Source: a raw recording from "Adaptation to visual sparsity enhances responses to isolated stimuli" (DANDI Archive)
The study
The authors image genetically targeted neurons of the motion-vision pathways in the optic lobe of living, head-fixed Drosophila by two-photon microscopy while the fly views light and dark patterns. They ask whether and how these neurons adapt to stimulus sparsity, that is, whether contrast changes are rare and isolated or dense.

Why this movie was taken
It is one of many recordings across cell types, and was not chosen for what it shows. Female, 2-7 days old; listed genotype nSyb-PhiC31, R59E08 SPARC-I-GC6f, R42F06. SPARC labelling puts the calcium sensor GCaMP6f (brighter = more calcium) in only a subset of direction-selective T4/T5 neurons. One optical plane, excitation 930 nm. Top panel: fluorescence. Bottom panel: difference from each pixel's median in this clip (grey none, white brighter, black dimmer). The clip is the first minute (0 to 59.69 s, 195 frames) of a 17 min recording; 4 raw frames are averaged per frame, at a stated 13 raw frames/s (the file also carries a rate of 3). Background subtracted, smoothed, enlarged 2x, fixed contrast; no further motion or bleaching correction. Speckle is photon noise; paired black and white edges may be tissue motion; faint stripes may be stray stimulus light. Scale, orientation, stimuli and their times are not recorded.

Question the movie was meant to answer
Does calcium in the labelled T4/T5 neurons change during the visual stimulation experiment, and if so where and when?

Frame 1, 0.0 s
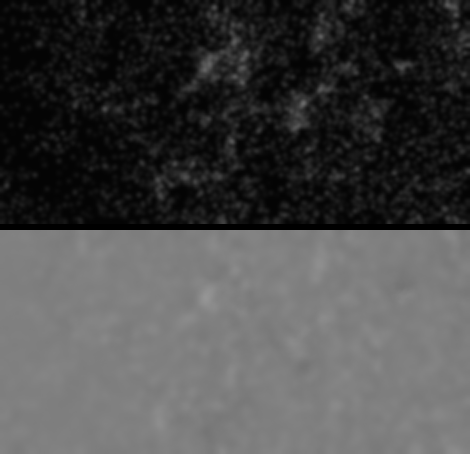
T4 and T5 neurons are the first direction-selective cells in the fly's motion pathway. From other work, T4 dendrites in the medulla compare brightening at neighbouring points in visual space, T5 dendrites in the lobula compare darkening, and both send axons to the four direction-specific layers of the lobula plate. Motion in a cell's preferred direction depolarises it and opens voltage-gated calcium channels, and GCaMP6f reports the resulting calcium rise within a fraction of a second, then fades more slowly. Because SPARC labels only some cells, responses of small groups of neurites may be separable. The experiment asks whether these responses depend on how rare or dense contrast changes are.

At the start, the labelled neurites look close to rest. A few faint, irregular patches, most clearly two near the middle of the plane, stand just above photon noise, as expected from a sensor that is dim at low calcium. They are probably dendritic or axonal arbors, but the plane does not reveal which neuropil this is, or T4 from T5. The difference panel is nearly flat; the upper-central patch is only slightly above its median, too weak in one frame to call a response.

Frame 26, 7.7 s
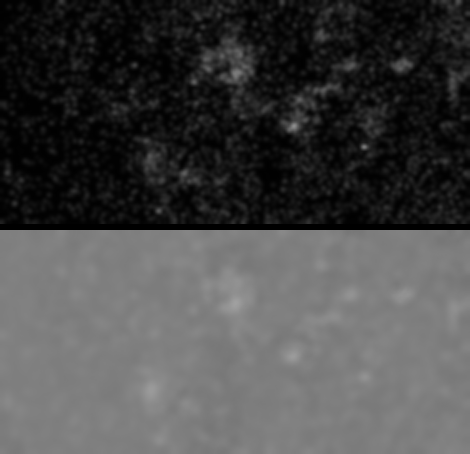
One small neurite, set apart from the two central patches, goes through a calcium rise lasting about seven seconds. A faint trace marks its site at the start; it is above its median from 0.3 s, climbs to its strongest at about 5.5 to 6.2 s, is still well raised at 7.1 s, and is back near its median now. At fly motor terminals GCaMP6f loses half its signal in about 0.4 s once strong firing stops (PMC4846379), so this long rise suggests sustained or repeated depolarisation of that cell. Its compact shape fits a single axon terminal or a tight cluster of neurites, which sparse labelling helps separate.

The central arbors do not share this time course. They flicker weakly, and the whole plane jitters only slightly, too little to produce a bright, lasting signal confined to one place. Photon noise in unlabelled tissue, which should rise with stray light from the display, stays low and steady meanwhile, so no brightness change is evident that could have driven the cell; spontaneous or tonic activity remains possible.

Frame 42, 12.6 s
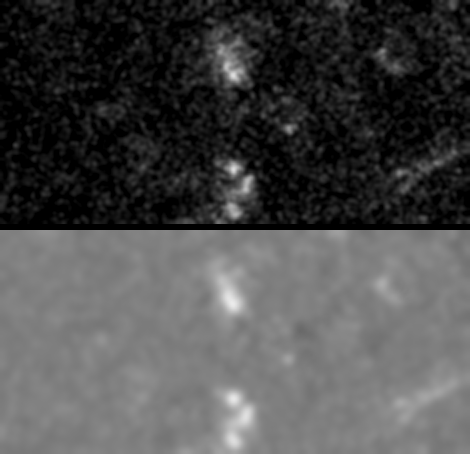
Calcium now rises in several labelled neurites one after another, so these T4/T5 arbors are active at different times rather than as one population. From 8.0 s a row of swellings running from the lower tip of one central arbor brightens together, peaks at about 8.6 s and is nearly back to baseline by 10.2 s. Their shared timing suggests varicosities of one neurite, or neighbours driven together. One limb of the upper arbor is strong from 9.8 to 11.4 s, dips, and is bright again at 12.6 s. The set-apart terminal active in the first seconds peaks again at 11.4 to 12.0 s and has largely faded now. At 12.0 s a separate patch low in the plane flashes and decays within about 0.6 s, and at 12.6 s a lower cluster of three or four bouton-like swellings lights up.

Brief, staggered signals fit cells with different receptive fields or preferred directions. Photon noise in unlabelled tissue begins to climb at about 8 s and keeps climbing, as it would if stray light from the display were gradually increasing, so a brightening scene, perhaps a slowly moving light edge, probably drives some of these responses. In other work T4 responds to moving brightness increments and T5 to decrements (PMC5582866). Small tissue movements reshape the upper arbor slightly; a faint oblique process that persists from 9.2 s may be either activity or movement.

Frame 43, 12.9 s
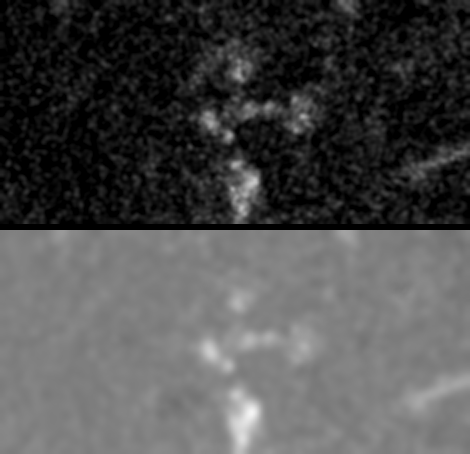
Calcium probably starts to enter a further group of T4/T5 neurites together. Within one 0.3 s step a beaded neurite with a hooked end, and the broad patch beyond its other end, all rise above their medians, while the lower cluster, which lit up at 12.6 s, strengthens further. The row of beads and the patch lie where faint traces were already visible at 0.0 s, so these are arbors that were in the plane at rest and have become brighter. Their shared onset suggests branches of one cell, or neighbouring cells with the same preferred direction reached by the stimulus at the same moment.

Meanwhile the upper arbor, bright at 12.6 s, has lost nearly half its excess signal but stays in place and above its median, and the set-apart terminal has returned to rest. Both falls are compatible with GCaMP6f decay after earlier calcium entry. The lower cluster's separate swellings merge into one tapering profile and the oblique process looks straighter, so a little tissue movement accompanies the activity, but most of the gain and loss here can be explained without a shift in depth.

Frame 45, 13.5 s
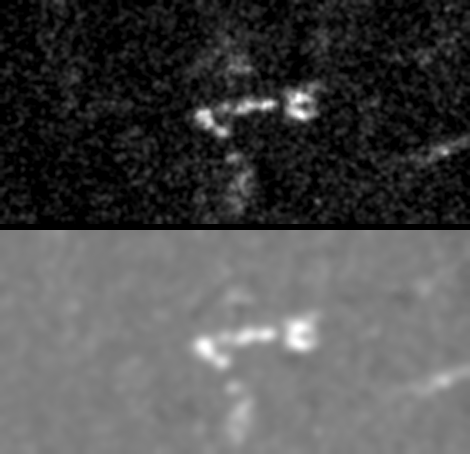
Calcium probably continues to build up in the beaded neurite and in the terminal beyond it, while it falls in the lower cluster. Both halves of the beaded neurite and the terminal gain at each step from 12.9 to 13.5 s, which suits calcium entry lasting more than one frame. The lower cluster loses more than half its signal over the same 0.6 s, so these T4/T5 sites are not driven as one. The upper arbor stays in place, a little above its median, and other faint arbors keep their positions, so the plane has probably not changed much.

The terminal has resolved into a compact, ring-like profile with a dim centre and a faint process leaving one side. It and the chain look sharper as well as brighter, partly because stronger signals stand out from photon noise, and slight tissue movement may add to this. The ring is probably a large terminal or a loop of varicosities, its dim centre perhaps an organelle that excludes the sensor; a small cell body with a dark nucleus is less certain without a scale.

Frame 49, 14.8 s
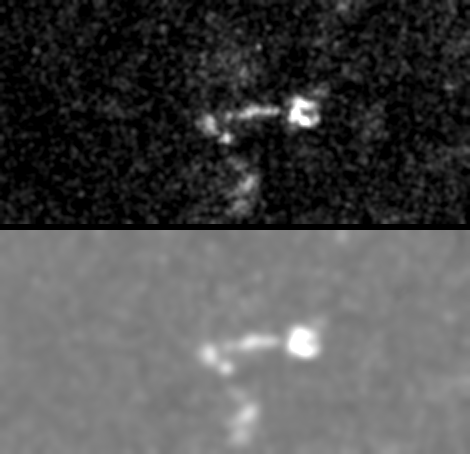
The ring-like terminal, the beaded neurite and the lower cluster now follow three different courses, the clearest sign so far that these T4/T5 sites can carry separate calcium signals. The beaded neurite peaks at 14.2 s and loses about half its signal by 14.8 s, while the ring-like terminal stays near the limit of the display. The lower cluster nearly returns to its median at 14.2 s, then rises again by 14.8 s, and the oblique process fades.

The terminal is probably holding raised calcium while GCaMP6f decays in the chain, as separate cells or unequally active branches could do. The lower cluster's second rise suggests renewed input, perhaps from another part of the stimulus. All of these profiles jitter slightly together, but the upper arbor stays in place, so a change of plane explains the opposite courses less well. Because the terminal reaches the display's limit, small changes in its calcium would be hidden.

The terminal's dim centre now opens to one side, between two bright lobes, so it is more likely a folded neurite or paired varicosities than a cell body around a nucleus.

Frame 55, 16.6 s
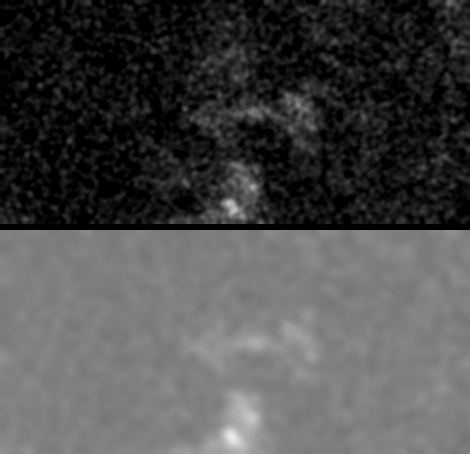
Calcium in the ring-like terminal probably falls here while the lower cluster stays active, so these T4/T5 neurites keep signalling independently. From 15.1 to 16.3 s the terminal dims step by step, yet it stays in place with sharp edges, as expected if calcium entry slows and GCaMP6f follows. The beaded neurite weakens more modestly. The lower cluster doubles at 15.1 s, completing the second rise that began at 14.8 s, and holds that level to 16.0 s.

At 16.6 s the terminal, chain and cluster all dim within 0.3 s, the cluster by about half and the terminal by more than two thirds. Such a shared fall could mean that a common input has ended and calcium is being cleared from all of them. Their outlines also blur and the terminal falls faster than GCaMP6f usually decays, so brief movement or loss of focus may contribute, although the upper arbor keeps its place. The terminal's dim centre looked enclosed again at 16.3 s, so its open side does not settle whether it is a folded neurite or a cell body.

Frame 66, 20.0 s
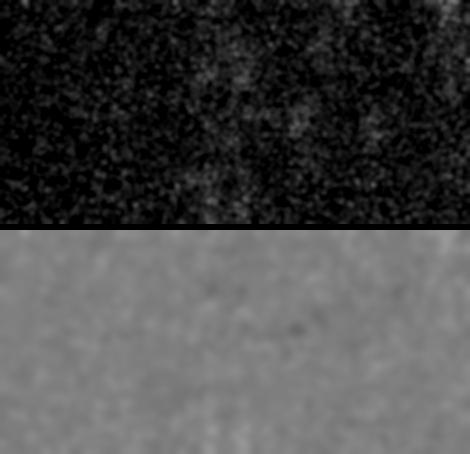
The labelled T4/T5 neurites fall back to a quiet, rest-like state, probably because calcium entry has stopped and GCaMP6f is decaying. At 17.2 s the beaded neurite is sharp again, yet the terminal and lower cluster stay dim, so most of the loss at 16.6 s was calcium leaving these neurites rather than loss of focus. By 17.8 s the chain is nearly gone and only a thin process marks the terminal's site. The lower cluster keeps a weak remnant to about 19 s, and by 20.0 s nearly everything sits at its median. The upper arbor stays faint but visible throughout.

Most of the loss takes about a second, a plausible pace for sensor decay. What remains at the terminal's site resembles its outline at the start of the movie, so its change of shape need not mean a shift in depth: once the bright loop fades, the resting neurite is what is left. Photon noise in unlabelled tissue stays high meanwhile, so the display has probably stayed bright, and steady light alone does not keep these cells active. The last faint vertical streaks near the cluster may be stray light or motion, so they are not evidence of new activity.

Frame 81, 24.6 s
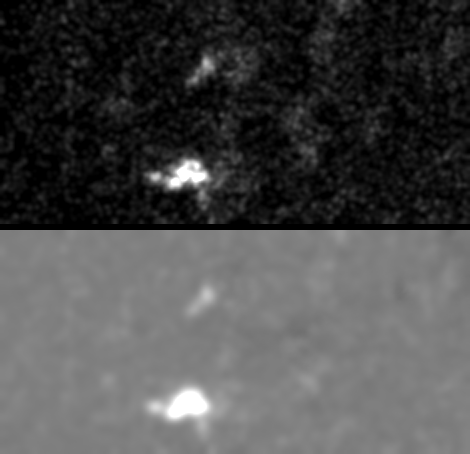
Strong calcium entry probably begins in one group of T4/T5 boutons after about four seconds of near-silence. From 20.0 to 23.1 s the labelled neurites stay near their medians, with only weak flicker. At 24.0 s a few small swellings off to one side rise slightly and the edge of the upper arbor is just visible. At 24.3 s a cluster of fused swellings is already bright, and by 24.6 s it is far above its median, with a smaller bouton at one end and a faint process leaving it. It lies beside the lower cluster seen earlier, more than a terminal's width away, where a faint resting patch was visible before, so it is a second lower cluster and probably a different neurite. One limb of the upper arbor brightens more modestly.

An onset within 0.6 s is well within GCaMP6f's reach. The other faint arbors stay in place without comparable brightening, which favours local activity over brain movement. Photon noise in unlabelled tissue has been falling since about 22 s, as it would if the display were darkening, so a passing dark edge may be the cause; moving brightness decrements are what T5 cells respond to in other work (PMC5582866). The two sites may be branches of one cell or separate cells driven together.

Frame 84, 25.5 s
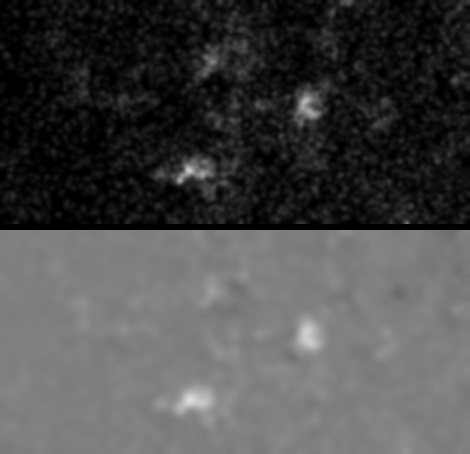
Calcium is probably being cleared from the second lower cluster while it builds up in the ring-like terminal, so the two sites follow opposite courses. The cluster falls at every step from 24.6 to 25.5 s, losing its saturated core and most of its end bouton. That suits GCaMP6f decaying after a brief calcium entry, and strengthens the reading of 24.6 s as a real transient. The upper arbor's limb is weaker and less regular in its decline, so shared drive with the cluster remains uncertain.

The ring-like terminal is barely visible at 24.9 s, clearer at 25.2 s and brightest at 25.5 s, when its curved outline around a dim centre, in the same place as in the earlier bout, identifies it. Its climb over several frames could mean continuing calcium entry, in a cell with a different receptive field or preferred direction. The tissue shifts slightly at 25.2 to 25.5 s, so movement may contribute a little. The photon noise that suggests a darkening display keeps falling, which makes a visual cause plausible but does not prove it.

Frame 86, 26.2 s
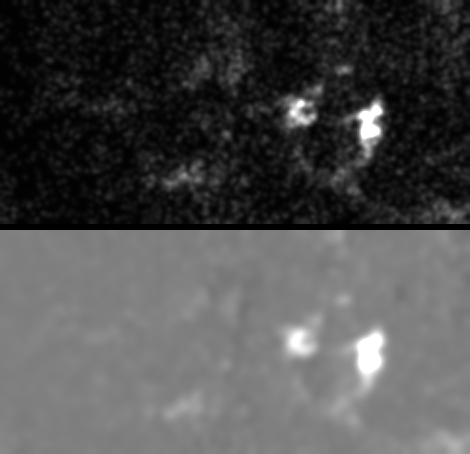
Calcium probably surges in a further group of T4/T5 boutons, on the far side of the ring-like terminal from the fading second lower cluster. These boutons are only a faint patch at 25.5 s, two bright swellings at 25.8 s, and by 26.2 s a fused profile that saturates the display, with a thin side process and a tapering neurite leading to a weaker patch. The ring-like terminal climbs more gradually, while the second lower cluster keeps decaying.

All three sites drift together by a small fraction of a terminal's width, so the brain is moving slightly. Movement could therefore change some outlines. But the outer boutons' faint resting trace in the same place, and their much larger gain, favour real calcium entry.

Activity has peaked or risen in turn at second lower cluster, terminal and outer boutons within about two seconds, while falling photon noise suggests that the display is darkening. A dark edge sweeping across a retinotopic map could do this, with T5 cells responding as it reaches their receptive fields, but three sites without stimulus records cannot show it.

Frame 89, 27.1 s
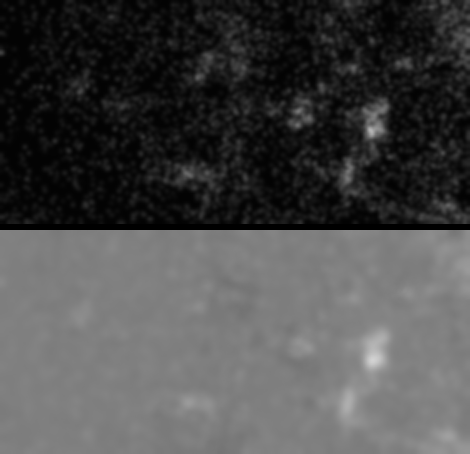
Calcium entry has probably stopped in both the ring-like terminal and the outer boutons, and GCaMP6f is now decaying in each on its own schedule. The terminal already weakens at 26.5 s and is a faint remnant by 26.8 s. The outer boutons still saturate the display at 26.5 s, resolve into two bright swellings at 26.8 s, and are dim but above their median at 27.1 s. Falling in the order they rose supports separately driven T4/T5 terminals, although saturation hides when the boutons truly peaked.

The boutons lose a little more than half their signal in 0.6 s, close to the half-time of about 0.4 s reported for GCaMP6f at fly motor terminals (PMC4846379), so no loss of focus is needed; the terminal falls somewhat faster. The neurite leading from the boutons dims in its middle while its far patch becomes more compact and slightly brighter at 27.1 s, which may be lingering calcium in that branch or a slight shift.

The set-apart terminal that was active in the first twelve seconds flashes at 26.5 s and quickly fades, and the outer swelling of the row rises weakly with it. As both lie at sites already known, brief activity is more likely than newly exposed tissue.

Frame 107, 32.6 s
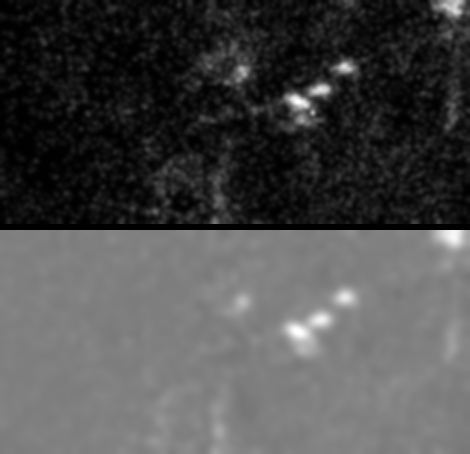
Several T4/T5 swellings probably take up calcium together after about four seconds of near-rest. The outer boutons and their far patch finish decaying by 28.0 s, as expected once calcium entry stops, and nearly all sites stay close to their medians through 29.8 s. The second lower cluster then rises weakly at 30.2 to 31.1 s, and a short neurite appears at the ring-like terminal's site at 31.7 s.

By 32.6 s three compact swellings, in line from that site, are strongly bright, with a dimmer patch beneath the first. They occupy the same places as the row that lit up at 8.6 s, and the outer two again rise together, so this is very probably the same neurite, or the same group of neighbours, being driven a second time. One limb of the upper arbor and a profile at the border of the field are also bright. Both of the row's rises come as photon noise in unlabelled tissue starts to climb from a low level, here at about 32 s, so a brightening display is a likely trigger and ON-sensitive T4 cells are likely members of the row.

A faint loop beside a straight process has become visible near the second lower cluster. Slight movement may have exposed them, but the row's return to known positions favours real calcium entry there.

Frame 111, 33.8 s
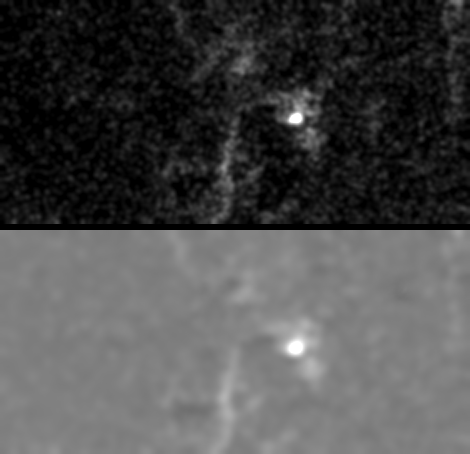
Calcium probably surges in one small bouton of the ring-like terminal while the brain moves more than usual. The row of three swellings and the profile at the field's border dim together at 32.9 s and the row is largely gone by 33.2 s. That is quick for GCaMP6f decay alone, so movement may contribute. A blurred bright patch remains beneath the row and resolves by 33.5 s into a looped outline with a brighter corner. By 33.8 s a compact bouton near that corner saturates the display, while the rest of the terminal changes much less. Such a local jump favours calcium entry, although the bouton could also have just come into focus.

The straight process sharpens over the same second, as the whole plane shifts by roughly a third of a terminal's width, the clearest displacement so far. At 33.5 s the process seems to run up to the upper arbor, but at 33.8 s its upper end appears to bend toward the terminal. It may be an axon supplying either arbor, or separate neurites overlapping at different depths. Its exposure, as the oblique strands beside it reshape, suits movement better than a calcium response. Photon noise keeps climbing, so the display is probably still brightening.

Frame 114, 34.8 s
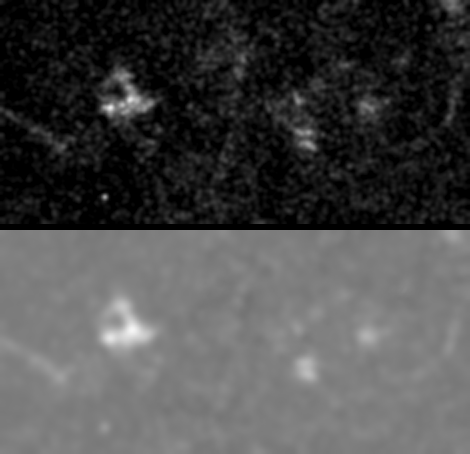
Calcium probably surges in a T4/T5 terminal that had been silent until now. The small bouton of the ring-like terminal already dims by 34.2 s, as expected if GCaMP6f is decaying after brief calcium entry, and at 34.5 s most labelled neurites, including the straight process, are faint.

By 34.8 s a triangular group of swellings around a dim centre is strongly bright, far from the other active sites, with an oblique process farther out. It stands where a faint patch was visible at rest, for example in the small swellings of 24.0 s, so this terminal was in the plane before and has brightened within 0.3 s. Meanwhile the plane has moved back close to its usual position, the upper arbor stays near its median, and the outer boutons rise only slightly. A local gain of this kind suits calcium entry better than a shift in depth. Two small swellings remain at the ring-like terminal's site.

The display is probably still brightening, judging from photon noise, so this may be another cell whose receptive field the stimulus has just reached. The straight process pointed to the upper arbor again at 34.2 s and is almost gone at 34.8 s, so its link to either arbor stays open, and its disappearance is probably the part of this scene that movement explains.

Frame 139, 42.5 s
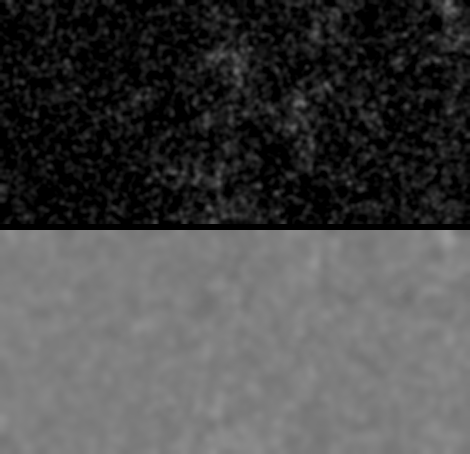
The labelled T4/T5 neurites return to a rest-like state, probably because calcium entry has stopped and GCaMP6f has decayed. The triangular group falls at every step from 34.8 s, is down to a weak remnant along its base by about 36 s and has faded by 37.2 s, while the oblique process and the ring-like terminal's two swellings go too. This orderly decline, with the upper arbor in place, confirms a real calcium transient.

The familiar arbors then stay faint and near their medians. The exceptions are brief: the profile at the border of the field brightens at 37.2 to 37.5 s, and a short process at the field's edge, in line with the straight process, brightens at 41.2 s and has faded by 42.5 s; activity and movement are both possible for each.

Photon noise in unlabelled tissue climbs until about 37 s and then stays high, so the display has probably become and remained bright while these cells are silent. That fits neurons that respond to moving contrast changes rather than to steady light. Strong signals have thus come in bouts separated by quiet seconds, as stimulus epochs would produce.

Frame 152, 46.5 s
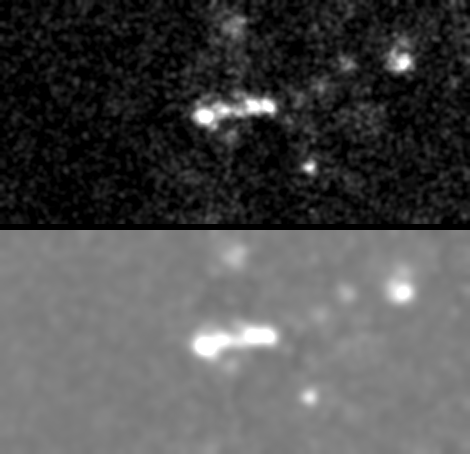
Calcium probably enters several T4/T5 neurites in turn, ending a quiet spell of nearly ten seconds in the main arbors. They stay near rest through 43.7 s, and a thin process at the field's edge at 44.3 s is gone by 45.2 s, too brief to separate activity from movement. At 44.9 s the set-apart terminal, the one active in the first seconds and at 11.7 s, jumps to full brightness within 0.3 s and stays there. From 45.5 s the row of swellings between it and the central arbors, last bright at 32.6 s, rises modestly, and an isolated bouton appears and strengthens. By 46.5 s the beaded neurite below the upper arbor, last active around 14 s, saturates the display, while the row dims.

All these sites lie where faint resting traces or earlier responses were seen, so their surges favour real calcium entry. The beaded neurite now brightens while the ring-like terminal stays near its median, although the two rose together at 12.9 s; they can therefore be driven separately. The upper arbor keeps its resting level, and a new patch above it lights up together with the beaded neurite, perhaps a branch or a neighbour sharing its input.

Photon noise begins to fall in these seconds, so the display may be starting to darken, a change that T5 cells could signal.

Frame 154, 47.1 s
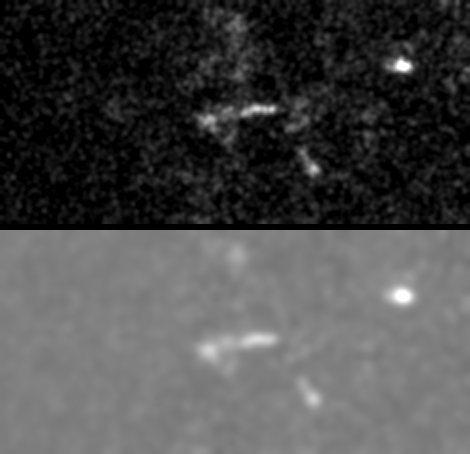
Calcium entry into the beaded neurite has probably stopped, and GCaMP6f is decaying there while the set-apart terminal stays active. The neurite dims at both steps, from saturating the display at 46.5 s to less than half that signal at 47.1 s. Its two halves fall almost in parallel, the thick end slightly more, as expected if calcium is cleared at similar rates along one branch; a pace near half in 0.3 to 0.4 s suits the sensor. The patch above the upper arbor dims on the same schedule, which supports a shared input or a shared cell. The set-apart terminal meanwhile still saturates its core, so it is driven separately.

Movement contributes little: the profiles drift slightly the same way and the beaded neurite looks thinner as its signal falls. The isolated bouton weakens at 46.8 s but stays well above its median, and at 47.1 s a short process leads from it toward the central arbors, as it briefly did at 46.2 s. The bouton is therefore probably a swelling on a neurite that reaches the ring-like terminal's neighbourhood, and its signal may be activity of that branch.

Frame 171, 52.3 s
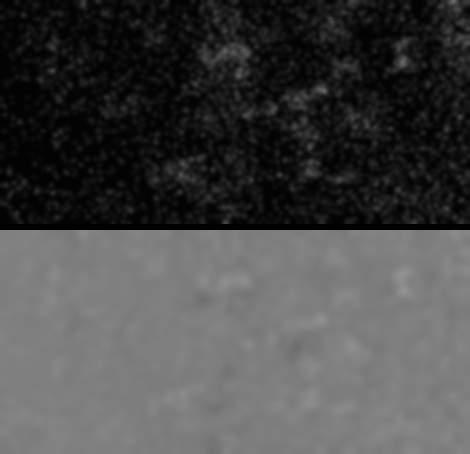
Calcium stays raised for over six seconds in the set-apart terminal and nearly as long in the isolated bouton, then falls in both at about the same time, so these T4/T5 sites were probably driven repeatedly or continuously until input stopped. The beaded neurite is nearly gone by 48.0 s, completing its separate decay. As it fades, a different, outlying chain of swellings, on the far side of the central arbors from the terminal and dark until now, brightens at 47.4 to 47.7 s and decays over about two seconds, so activity has moved to another cell or branch. The terminal still saturates the display through 51.1 s, while the bouton strengthens to about 49.5 s as its attached process stays faint, a local gain that favours activity in the bouton itself.

Between 48.9 and 51.1 s the terminal separates into two lobes, so paired varicosities are likely. Both sites then dim from 51.1 to 51.4 s and are near rest at 52.3 s, a pace that suits GCaMP6f decay. The upper arbor and other faint neurites remain visible, so loss of focus is unlikely. Photon noise in unlabelled tissue falls through these seconds and levels off at about 51 s, just as both sites go quiet. The shared ending may therefore mark the end of a darkening epoch on the display, although stimulus records would be needed to show it.

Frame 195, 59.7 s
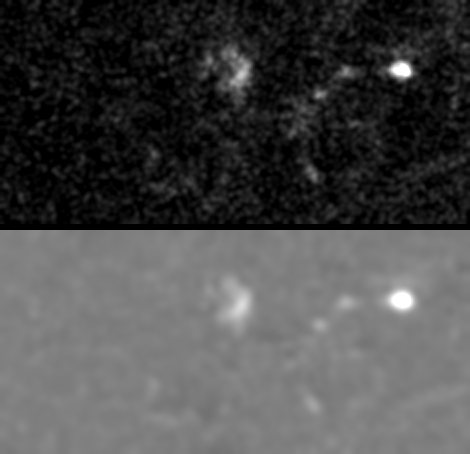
Calcium probably enters several T4/T5 neurites in turn, after about four seconds in which all the labelled arbors stay close to their medians. A small swelling at the ring-like terminal's edge rises weakly from 56.6 s. At 57.5 to 58.5 s the row of swellings seen at 8.6, 32.6 and 45.8 s is strongly bright, and by 59.7 s it has fallen to weak remnants almost in place, as expected if calcium entry was brief and GCaMP6f is decaying. Meanwhile one limb of the upper arbor rises from 58.8 s, and the set-apart terminal, at rest since 52.3 s, saturates the display at 59.7 s. A faint process also appears at the isolated bouton's site.

Opposite changes at sites already in view favour separately driven neurites over a depth shift. Row, upper-arbor limb and set-apart terminal also became active in this order between 8 and 12 s, about 49 s earlier, and both times photon noise in unlabelled tissue had just begun to climb. A repeated brightening stimulus reaching the same receptive fields in the same order would explain this.

Over this minute, calcium very probably changes in local, staggered bouts that tend to accompany apparent changes in display light. Without stimulus records the visual cause is likely rather than proven, and adaptation cannot be judged.

